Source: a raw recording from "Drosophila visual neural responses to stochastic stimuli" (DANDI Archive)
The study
The authors image neurons of the motion-detection circuit in the optic lobe of living fruit flies during visual stimulation. They alter ion channel expression in single cell types and ask how the timing of excitatory and inhibitory inputs to the direction-selective T4 and T5 cells relates to the speed tuning of motion detection. Mi1 is one of the excitatory medulla inputs to T4.

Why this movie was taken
It is one of many recordings in the collection, from a female control fly with no manipulation listed (Mi1_GC6f). One panel shows GCaMP6f fluorescence in Mi1 neurons, brighter when calcium rises. The session used visual stimuli, but what was shown during this clip, and when, is not stored. The clip is an excerpt (raw frames 9051-9830 of 11576), with 4 raw frames averaged per movie frame: 195 frames, 0 to 59.69 s, about 0.31 s apart, assuming the stated 13 Hz rate (the series header says 3 Hz, taken to be an error). Faster changes are blurred. Stored frames appear already motion-corrected, which can leave black margins and jumps; bleaching is not corrected. Smoothing is 1 px and contrast is fixed. Uniform flicker or horizontal stripes are probably stray stimulus light. Scale is not recorded; the picture may be rotated or mirrored. The clip was not chosen for its content and may be uneventful.

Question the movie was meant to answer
Does calcium in control Mi1 neurons change over time during a visual stimulation session, and if so, where and how?

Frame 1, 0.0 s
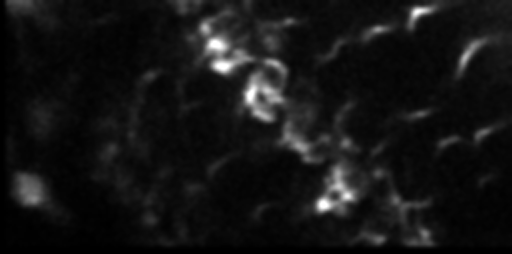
Mi1 neurons are columnar cells of the fly's medulla, one for each point of the visual field. Earlier work shows that L1 lamina neurons release glutamate, which inhibits Mi1. When light rises, L1 hyperpolarises and releases less, so Mi1 is freed from inhibition and depolarises. Calcium then enters through voltage-gated channels, and the Mi1 terminals in layers M9/10 release acetylcholine onto T4 dendrites. T4 compares this excitation with inputs that arrive at other times, so the kinetics of Mi1 help set the speed to which T4 is tuned. This control fly has intact channel expression, and GCaMP6f reports how its Mi1 calcium changes over time.

In this frame, Mi1 arbors form a slanted row of brighter clusters, probably neighbouring columns cut within one synaptic layer. M5, where Mi1 dendrites receive glutamate (PMC6845231), is the likeliest: an isolated round body, probably a soma, lies to one side, with fainter clusters, perhaps M1 arbors, between it and the row, while thin axon-like segments continue beyond the row, presumably toward M9/10. Other control flies show the same order. Some branches curl around dark centres, perhaps enclosing other neurons' processes. The clusters differ in brightness, but one frame cannot separate higher calcium from more indicator or better focus. It provides only a starting level, and the visual stimulus at this moment is unknown.

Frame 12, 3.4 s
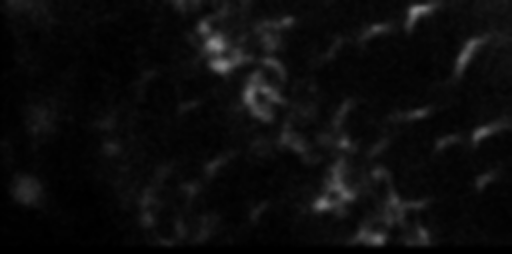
Calcium in the Mi1 arbors is probably falling from a higher starting level. Over 3.4 s the main row of clusters dims gradually, the ring-shaped arbor included, while the fainter arbor linking it to the next bright cluster loses most of its signal within about 1.2 s. The round body, possibly a soma, dims as well. The thin neurites to the side keep much more of their brightness, and the arbors at the near end of the row change little, so a uniform loss of excitation light or bleaching would not explain the pattern.

If this is calcium, less of it is entering through voltage-gated channels than pumps and exchangers remove, perhaps because L1 glutamate is again holding Mi1 down or because an earlier response is adapting. GCaMP6f usually decays in under a second, so the slow fall would follow calcium itself. Tissue drifting in depth could also contribute, since some faint processes near the edge become slightly clearer as the clusters fade.

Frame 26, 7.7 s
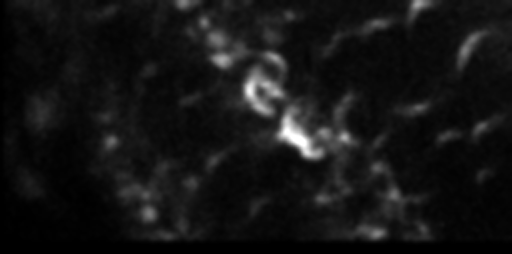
Calcium is probably rising in a few Mi1 columns while others stay low, as expected if each column reports light change at its own point in the visual field. The ring-shaped arbor and its neighbours first dim to a low at about 5 s. By 6.2 s the ring has recovered, and the linking arbor beside it then climbs steeply to become the brightest structure by 7.7 s. The cluster further along the row had faded by 5.5 s and recovers only slightly. Some thin neurites also brighten, but far less than the linking arbor.

Local brightening could release these cells from L1's glutamate, letting calcium enter their arbors and, further down the axon, their terminals onto T4. The staggered rise would suit a pattern crossing neighbouring columns, but the stimulus is unknown. A frame shift at 6.2 s means refocusing may explain part of that step, including the clusters that appear on the far side within that single step. The linking arbor's later rise, with its shape held, favours calcium, and its recovery argues against bleaching as the cause of its earlier loss.

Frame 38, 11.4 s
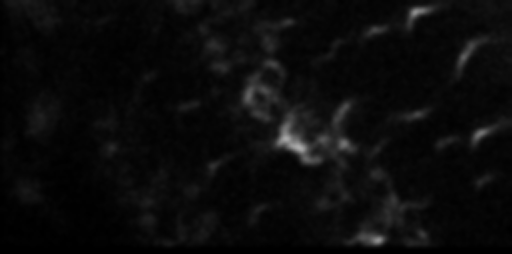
Mi1 calcium probably stays high in the two most active columns for about 3 s, then falls quickly in both. The linking arbor holds near its peak until 10.8 s while the ring-shaped arbor declines by about a third. Between 10.8 and 11.4 s both lose about half their signal, the ring slightly more, yet their outlines persist. Weaker clusters on the far side had dropped at about 8.9 s, so the columns do not share one time course, although a frame shift then may have moved those clusters out of focus.

The plateau implies that calcium entry kept pace with removal. The abrupt fall is slow enough for GCaMP6f to follow and would fit a light decrement: L1 releases glutamate, and glutamate-gated GluClα chloride channels would inhibit Mi1. In other work, losing GluClα throughout the brain abolishes Mi1's light responses but losing it in Mi1 alone does not, so GABA receptors and parallel routes also take part (PMC6845231). Less acetylcholine would then reach T4. Several thin neurites lose a third to two thirds in the same step, so their axonal calcium may fall too, or defocus may add to it. Two other neurites hold their brightness and the near-end cluster loses less, which argues against a purely uniform loss of light.

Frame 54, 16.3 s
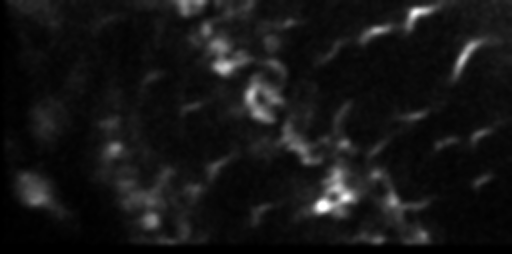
Calcium in the Mi1 arbors probably runs down to a common low, then rises abruptly in many columns at once. The ring and linking arbor keep dimming until about 15 s, so the earlier fall was the start of a slower decline. The ring-shaped cluster beyond the linking arbor begins to recover by 15.4 s, and within the next 0.9 s it becomes the brightest structure. The ring, its neighbours at the other end of the row and the far-side clusters also brighten strongly, while the linking arbor recovers only partly and the near-end cluster stays dim.

A light increase over much of the visual field could do this by silencing L1's glutamate release, letting many Mi1 cells depolarise together and excite T4; the stimulus is unknown. Uneven responses would reflect local contrast or each column's recent activity. One far-side round body, probably a soma, brightens too, a frame or two behind the leading cluster, consistent with calcium rising beyond the arbors. Some neurites brighten but others barely change, which argues against uniform stray light; a small focus change could contribute.

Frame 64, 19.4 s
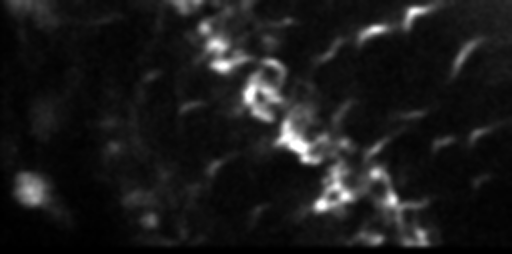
Calcium probably keeps rising along the main row of Mi1 arbors, with the columns now closer to a shared high level. The linking arbor, which lagged at 16.3 s, gains signal by 16.9 s, rises only slowly, then climbs steeply between 18.8 and 19.4 s to become the row's brightest arbor. The ring-shaped arbor rises earlier, by about 17.2 s, and again in that last step. The cluster that led the previous rise peaks at 16.9 s and slips slightly.

This staggering would fit local brightening reaching columns at different times, each freed from L1's inhibition and sending more acetylcholine to T4; the stimulus is unknown. The late step recruits several arbors together, the near-end clusters included, while one thick neurite dims, so extra light everywhere is unlikely, but a depth change is possible.

The far-side clusters fade to about half between 16.3 and 19 s as the main row stays high. They may belong to columns viewing different contrast, or be leaving the focal plane, which would make part of their earlier surge a focus effect. The probable soma doubles by 17.8 s, after the leading cluster has already peaked, as slower somatic calcium would.

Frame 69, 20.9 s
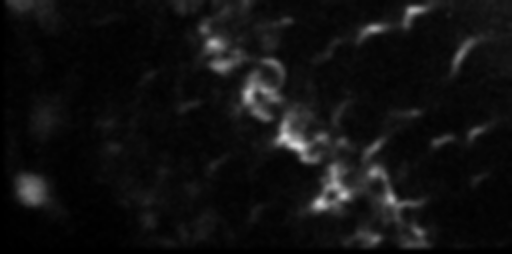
Calcium probably holds at a shared high level in the main row of Mi1 arbors for about 1.2 s, then falls in all of them together. The ring-shaped and linking arbors stay bright until 20.6 s, with only small fluctuations, while the near-end clusters climb to their own peak at about 20 s. By 20.9 s all have dimmed sharply without changing outline.

During the plateau, calcium entry would match removal. A wide light decrement could then restore L1's glutamate release, close Mi1's calcium channels and reduce acetylcholine release onto T4, but the stimulus is unknown. GCaMP6f can follow a fall this fast.

However, the last step also dims the neurites and the probable soma by roughly a quarter to a third, nearly as much as the ring and linking arbors. Calcium may fall throughout these cells, but a brief loss of excitation light or a depth change may explain part of this single step. The far-side clusters were already low and drop again with the row.

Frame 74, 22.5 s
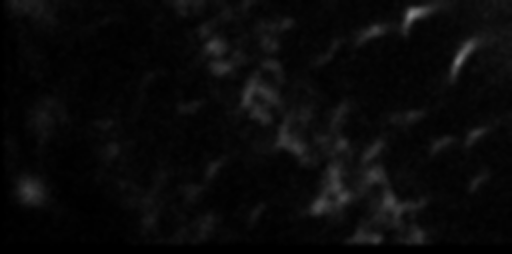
Mi1 calcium probably keeps running down across the main row, so the drop at 20.9 s began a sustained decline and was not merely a brief loss of light. The linking and ring-shaped arbors fall together, each losing nearly half its remaining signal by about 21.5 s and most of its contrast by 22.5 s. The ring-shaped cluster beyond the linking arbor keeps more signal until 22.2 s, then fades too.

With calcium entry reduced, pumps and exchangers would clear the arbors, and T4 should receive less acetylcholine. Renewed L1 inhibition after a light decrement could do this, with columns differing in timing or starting calcium; adaptation is another possibility. The probable soma dims smoothly over the same 1.5 s, suggesting that the decline extends beyond the arbors.

The two thickest neurites dip at 21.2 s and then hold or partly recover as the arbors keep falling, which argues against bleaching or uniform light loss. The last step also blurs fine neurites, so motion or defocus probably exaggerates its drop.

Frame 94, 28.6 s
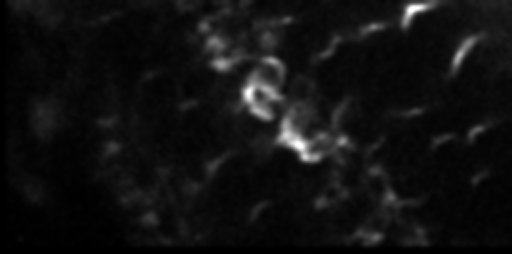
Calcium probably rises again in two neighbouring Mi1 columns, while those beyond stay low. The main row bottoms out near 24.6 s. The ring-shaped arbor and the clusters at its end of the row then recover gradually from 25.5 s, while the linking arbor stays dim until 26.5 s, climbs steeply by 27.7 s and is among the brightest arbors by 28.6 s.

The ring also led the linking arbor in both earlier rises. In other work, Mi1 calcium peaks and settles to a plateau within 2 s of a light step (PMC6845231), so a lag of about a second probably reflects when light changes at each column's point in space, perhaps a repeating or moving pattern. Renewed release from L1 inhibition would restore acetylcholine output to T4.

Most structures, neurites included, brighten briefly at 23.4 s, so that blip is probably movement. The probable soma decays smoothly to almost nothing by about 25.5 s and stays dark with the cluster beyond the linking arbor, which fits slow clearance of somatic calcium without a depth change. Largely stable neurites and arbor shapes between 25.5 and 27.7 s favour calcium for the main rise.

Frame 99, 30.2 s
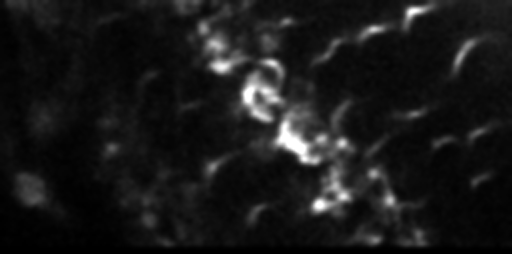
Calcium probably now rises in the next Mi1 column along the row, so activity has reached the ring, the linking arbor and then the cluster beyond it. That ring-shaped cluster is dim at 28.6 s, brightens from 28.9 s, first at one bouton-like spot and then along its branches, and is among the brighter arbors by 30.2 s. The ring and linking arbor stay high meanwhile.

The onset follows the linking arbor's steep climb by roughly 1.5 s, so an edge or patch of light moving across neighbouring points of the visual field could release each column from L1 inhibition in turn and pass excitation to successive T4 cells. The stimulus is unknown, and at 16.3 s this same cluster led, so the order is not fixed.

The probable soma reappears from about 29.5 s, about half a second after the cluster, which could be calcium or a return to focus. In the last step most arbors and several neurites brighten and sharpen together, so refocusing probably exaggerates that rise; the cluster's earlier growth, with most neurites steady or blurrier, favours calcium.

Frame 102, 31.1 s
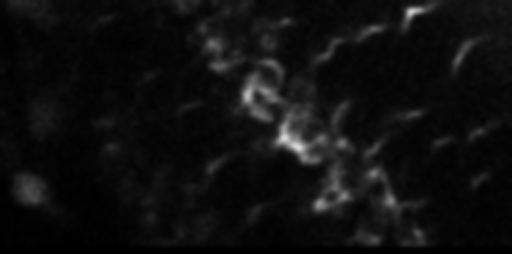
Calcium probably falls together in all three columns that had risen one after another, and in the rest of the main Mi1 row. The arbors hold near their peak until 30.5 s, then the ring-shaped arbor, the linking arbor and the cluster beyond it lose about half their signal by 31.1 s, keeping their outlines. The linking arbor stays the brightest of them.

A staggered rise followed by a shared fall also occurred around 20 s. A single edge crossing the columns would more simply make them fall in turn, so a wide light decrement now seems a better guess for the fall: L1 would release glutamate onto many Mi1 cells at once, cutting their calcium entry and acetylcholine output to T4. The stimulus remains unknown.

The probable soma and most neurites dim by about a third to a half over the same 0.6 s. The fall may therefore run through whole Mi1 cells, axons included, but the neurites cannot exclude a brief loss of light or a depth change, and the frame is blurred at 30.8 s. The arbors are still dim once they sharpen again.

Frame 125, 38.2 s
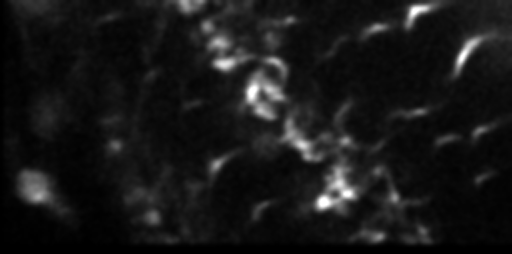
Mi1 calcium probably runs down to another shared low, then recovers column by column before a steep rise. The ring-shaped arbor brightens briefly at 33.8 s but sinks again to its low at about 35 s; it and its neighbours then regain signal from 35.4 s, and the cluster beyond the linking arbor begins modestly by 36.9 s. The linking arbor stays low until then, but by 38.2 s all three are bright, the cluster beyond most strongly.

Lows near 5, 15, 25 and now 35 s suggest a repeating stimulus. Three other control flies show a similar cycle of about 10 s, which makes a slow internal rhythm or repeated tissue movement less likely. A wide light increase could produce the steep phase by releasing many columns from L1 inhibition and raising acetylcholine output to T4; local contrast could set the earlier differences.

The probable soma fades by 32.3 s and returns only with the steep rise, just after the cluster beyond. It also brightened with that cluster at 16.3 s and around 29.5 s, so they may belong to one cell. The thick curved neurite brightens while the arbors are low, so some focus change remains likely.

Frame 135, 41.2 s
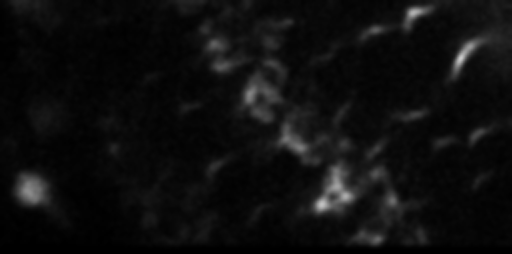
Mi1 calcium probably stays high along the main row for about 2.4 s, then drops in most columns together. The ring-shaped and linking arbors peak at about 39.7 s and ease off until 40.6 s, then lose nearly half their signal by 41.2 s with outlines intact. The cluster beyond the linking arbor keeps more, as it did around 21 s, and so does the probable soma, which weakly supports their belonging to one cell.

Abrupt falls have now come near 11, 21, 31 and 41 s. That regularity favours a timed visual stimulus, with each fall perhaps marking a wide light decrement or the end of a stimulus epoch, when L1 inhibition returns and acetylcholine output to T4 declines. In other work, Mi1 calcium settles to a plateau during a 5 s flash (PMC6845231), so lasting brightness could sustain these plateaus; they could also be many rapid responses blended by GCaMP6f and frame averaging.

The thick curved neurite stays fairly bright, arguing against uniform light loss. The far-side clusters fade gradually before the drop, so defocus or a separate calcium decline may act there.

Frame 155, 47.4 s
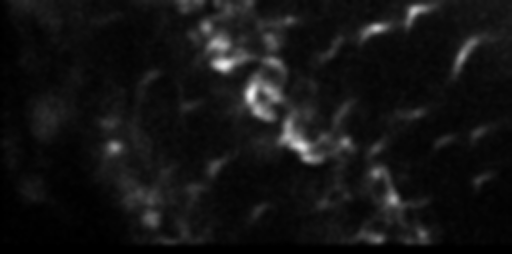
Mi1 calcium probably bottoms out along the main row, then rises in several columns while the cluster beyond the linking arbor stays silent. The ring and this cluster rebound slightly at 42.2 s, so the drop at 41.2 s was only the first step. Most arbors have fallen sharply by 43.4 s and reach a low near 45 s, in keeping with the roughly 10 s rhythm. The ring and its neighbours lead the recovery by 46.5 s, and by 47.4 s the linking arbor is bright too.

The cluster beyond has almost vanished by 46.5 s, as has the probable soma, strengthening the guess that they belong to one cell. That cell's column may see no local light increase, or its own increase may come later, so L1 would still hold it down and its T4 targets would get less acetylcholine.

The thick neurite also dims early, so light loss or defocus may deepen the fall. The far-side clusters return with the rise, and refocusing could contribute, but sharp neighbouring arbors make defocus a weaker explanation for the silent cluster.

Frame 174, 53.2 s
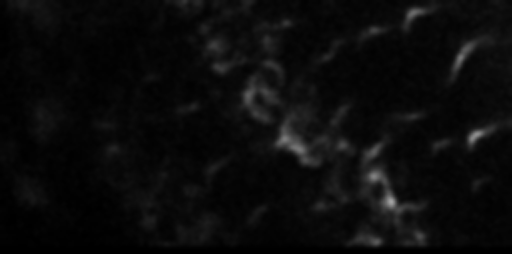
Mi1 calcium probably rises further in both the ring-shaped and linking arbors, which peak together at about 49.8 s, before both fall sharply between 50.5 and 51.4 s. That places another drop about 10 s after the last one, supporting a timed stimulus whose light decrement or epoch end restores L1 inhibition. The fall then slows until about 52.3 s and deepens by 53.2 s, so calcium removal seems to outpace entry in stages, and T4 should receive less acetylcholine.

The near-end cluster, farthest from the ring, brightens most between 48.3 and 50.5 s and holds its signal better until 52.3 s. The column next to the linking arbor stays faint throughout, perhaps because its point in space sees little contrast.

A neurite beside the near-end cluster rises and falls closely with it, so it is probably that column's own axon carrying calcium past the arbor. The far-side clusters fade from 48.3 s while another neurite beyond the row strengthens and stays bright past the drop, so a tilt or depth shift may also contribute to the differences; it cannot easily explain the abrupt fall in arbors that keep their outlines.

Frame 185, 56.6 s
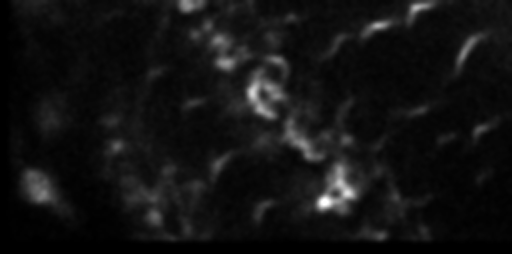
Mi1 calcium probably reaches its low near 54.8 s, then rises first in the cluster beyond the linking arbor, the column that stayed silent through the last cycle. One bouton-like spot there lights up by 55.4 s while the ring recovers only faintly. By 56.0 s the ring, linking arbor and far-side clusters rise too. The linking arbor recovers less, and the near-end cluster stays dim.

This closely repeats the rise after 14.8 s, 40 s earlier, just as the silent cycle resembled the one near 7.7 s. A sequence of about four 10 s stimulus epochs could therefore be repeating, each releasing different columns from L1 inhibition and exciting different T4 cells. That column's earlier silence was thus probably epoch-specific rather than a lack of contrast at its point in space.

The probable soma brightens after the cluster's first spot, as slower somatic calcium in the same cell might. A small frame shift and dimming neurites at the near end mean a tilt or depth change may add to the differences.

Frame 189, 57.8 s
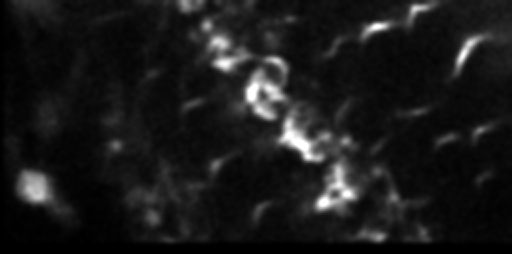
Calcium probably reaches its peak in the Mi1 column that led this rise and then levels off while its neighbours catch up, so the main row approaches a shared high level. The leading cluster is at its maximum from 56.9 s and its bouton-like spot dims only slightly by 57.8 s. The linking arbor climbs from 56.6 s, more than doubling to be among the brightest by 57.8 s. The ring strengthens alongside it, and the clusters at its end of the row gain most in the last step. Local brightening reaching these columns later, lifting L1 inhibition and raising acetylcholine output to T4, could explain this.

The same catch-up followed the rise at 16.3 s, supporting a 40 s repeat, although the linking arbor then rose slowly before its steep climb, so the match is imperfect. The probable soma doubles over this interval and still brightens after the leading cluster has levelled off, which would suit slower somatic calcium.

The far-side clusters only fluctuate, with no lasting change, while the thick curved neurite brightens. A small depth shift could cause this and may enhance the row's rise.

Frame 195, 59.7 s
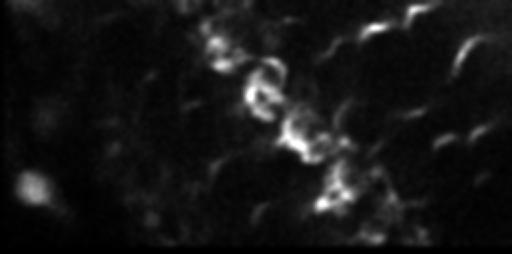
Mi1 calcium probably holds at a shared high level along the main row, with entry roughly balancing removal and acetylcholine output to T4 likely sustained. The ring-shaped and linking arbors and the cluster beyond stay bright for the whole 1.9 s. The ring and linking arbors dip slightly around 58.5 s, when some neurites blur, so motion or defocus may cause it, and a slight dimming by 59.7 s is too small to count as a new fall.

The same plateau occurred 40 s earlier, but the linking arbor's late steep climb does not clearly recur, so the repeat is approximate. The clip ends before the next drop, expected near 61 s, could test the 10 s rhythm.

The far-side clusters lose about half their signal and the probable soma about a quarter while the row holds. Calcium may be falling there, but a depth shift is also plausible for the far-side clusters, whose brightness has tended to follow frame displacement. Across the clip, Mi1 calcium probably does change, in repeated, column-specific rises and shared falls; without stimulus timing, their link to light remains a guess.

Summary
Mi1 neurons carry brightness increases from each point of the visual field to T4. In other work, light reduces L1's inhibitory glutamate release, so Mi1 depolarises, calcium enters and acetylcholine excites T4; GABA and parallel routes also shape the response (PMC6845231). Here, GCaMP6f signal rose and fell repeatedly in the main row of Mi1 arbors, which lies between a probable soma and onward axons and is therefore probably layer M5, upstream of the terminals onto T4. It ran down to lows near 5, 15, 25, 35, 45 and 55 s, recovered over one to several seconds, often at different times in neighbouring columns, then held high. Most arbors dropped together near 11, 21, 31, 41 and 51 s, roughly every 10 s.

Columns differed between cycles. The cluster beyond the linking arbor led near 16 and 55 s, followed its neighbour near 30 s and was silent near 47 s. The row ended high at 59.7 s, so bleaching does not explain the falls. Three of four other control flies show a cycle of about 10 s, which favours a timed visual stimulus over tissue movement or an internal rhythm. Light changes acting through L1 are the likeliest cause, but this is a guess, and tissue movement probably altered some signals.

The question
Yes, calcium in these control Mi1 neurons probably changed, and the movie answers the question partly. The clearest evidence is the cluster beyond the linking arbor, which is bright at 16.3, 30.2 and 59.7 s but nearly absent at 47.4 s, when the ring and linking arbor beside it are bright and sharp. The linking arbor is modest at 16.3 s and strong at 30.2 s. The abrupt falls (10.8–11.4, 20.6–20.9, 30.5–31.1, 40.6–41.2 and 50.5–51.4 s) mostly kept arbor outlines. Neurites dimmed nearly as much in the steps near 21 and 31 s but much less near 41 and 51 s, so single steps are weaker evidence than the lasting declines.

Without stimulus timing, the movie cannot show that light drove these changes. Depth shifts, uncorrected by in-plane registration, leave amplitudes uncertain, and the averaging hides Mi1's fast kinetics. T4 output is inferred, since its input layer is probably out of view.

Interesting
First, the probable soma follows the cluster beyond the linking arbor through the whole clip (correlation 0.95) and much less closely the other clusters, usually rising a frame or two later. They may belong to one cell whose calcium reaches the cell body. Confidence is moderate; sparse labelling or tracing through a volume would test it.

Second, far-side clusters brighten with several rises but fade while the main row stays high (compare 47.4 with 59.7 s). They are probably Mi1's M1 arbors, perhaps with briefer calcium or from other columns. Confidence is low because their brightness also tends to follow frame displacement; multi-plane imaging with a calcium-insensitive marker would separate these.

Third, rises are often staggered but falls shared, with plateaus of seconds and an approximate 40 s repeat of which columns are active. This could reflect four stimulus epochs; Mi1 is known to hold a plateau during lasting light (PMC6845231), or fast responses may be blended. Confidence is fairly high for the 10 s rhythm and moderate for the 40 s repeat: the clip covers it only once and a half, but another control fly's activity pattern also matches itself best 40 s later. Aligning the full recording to stimulus timing and mapping each column's receptive field would test it.

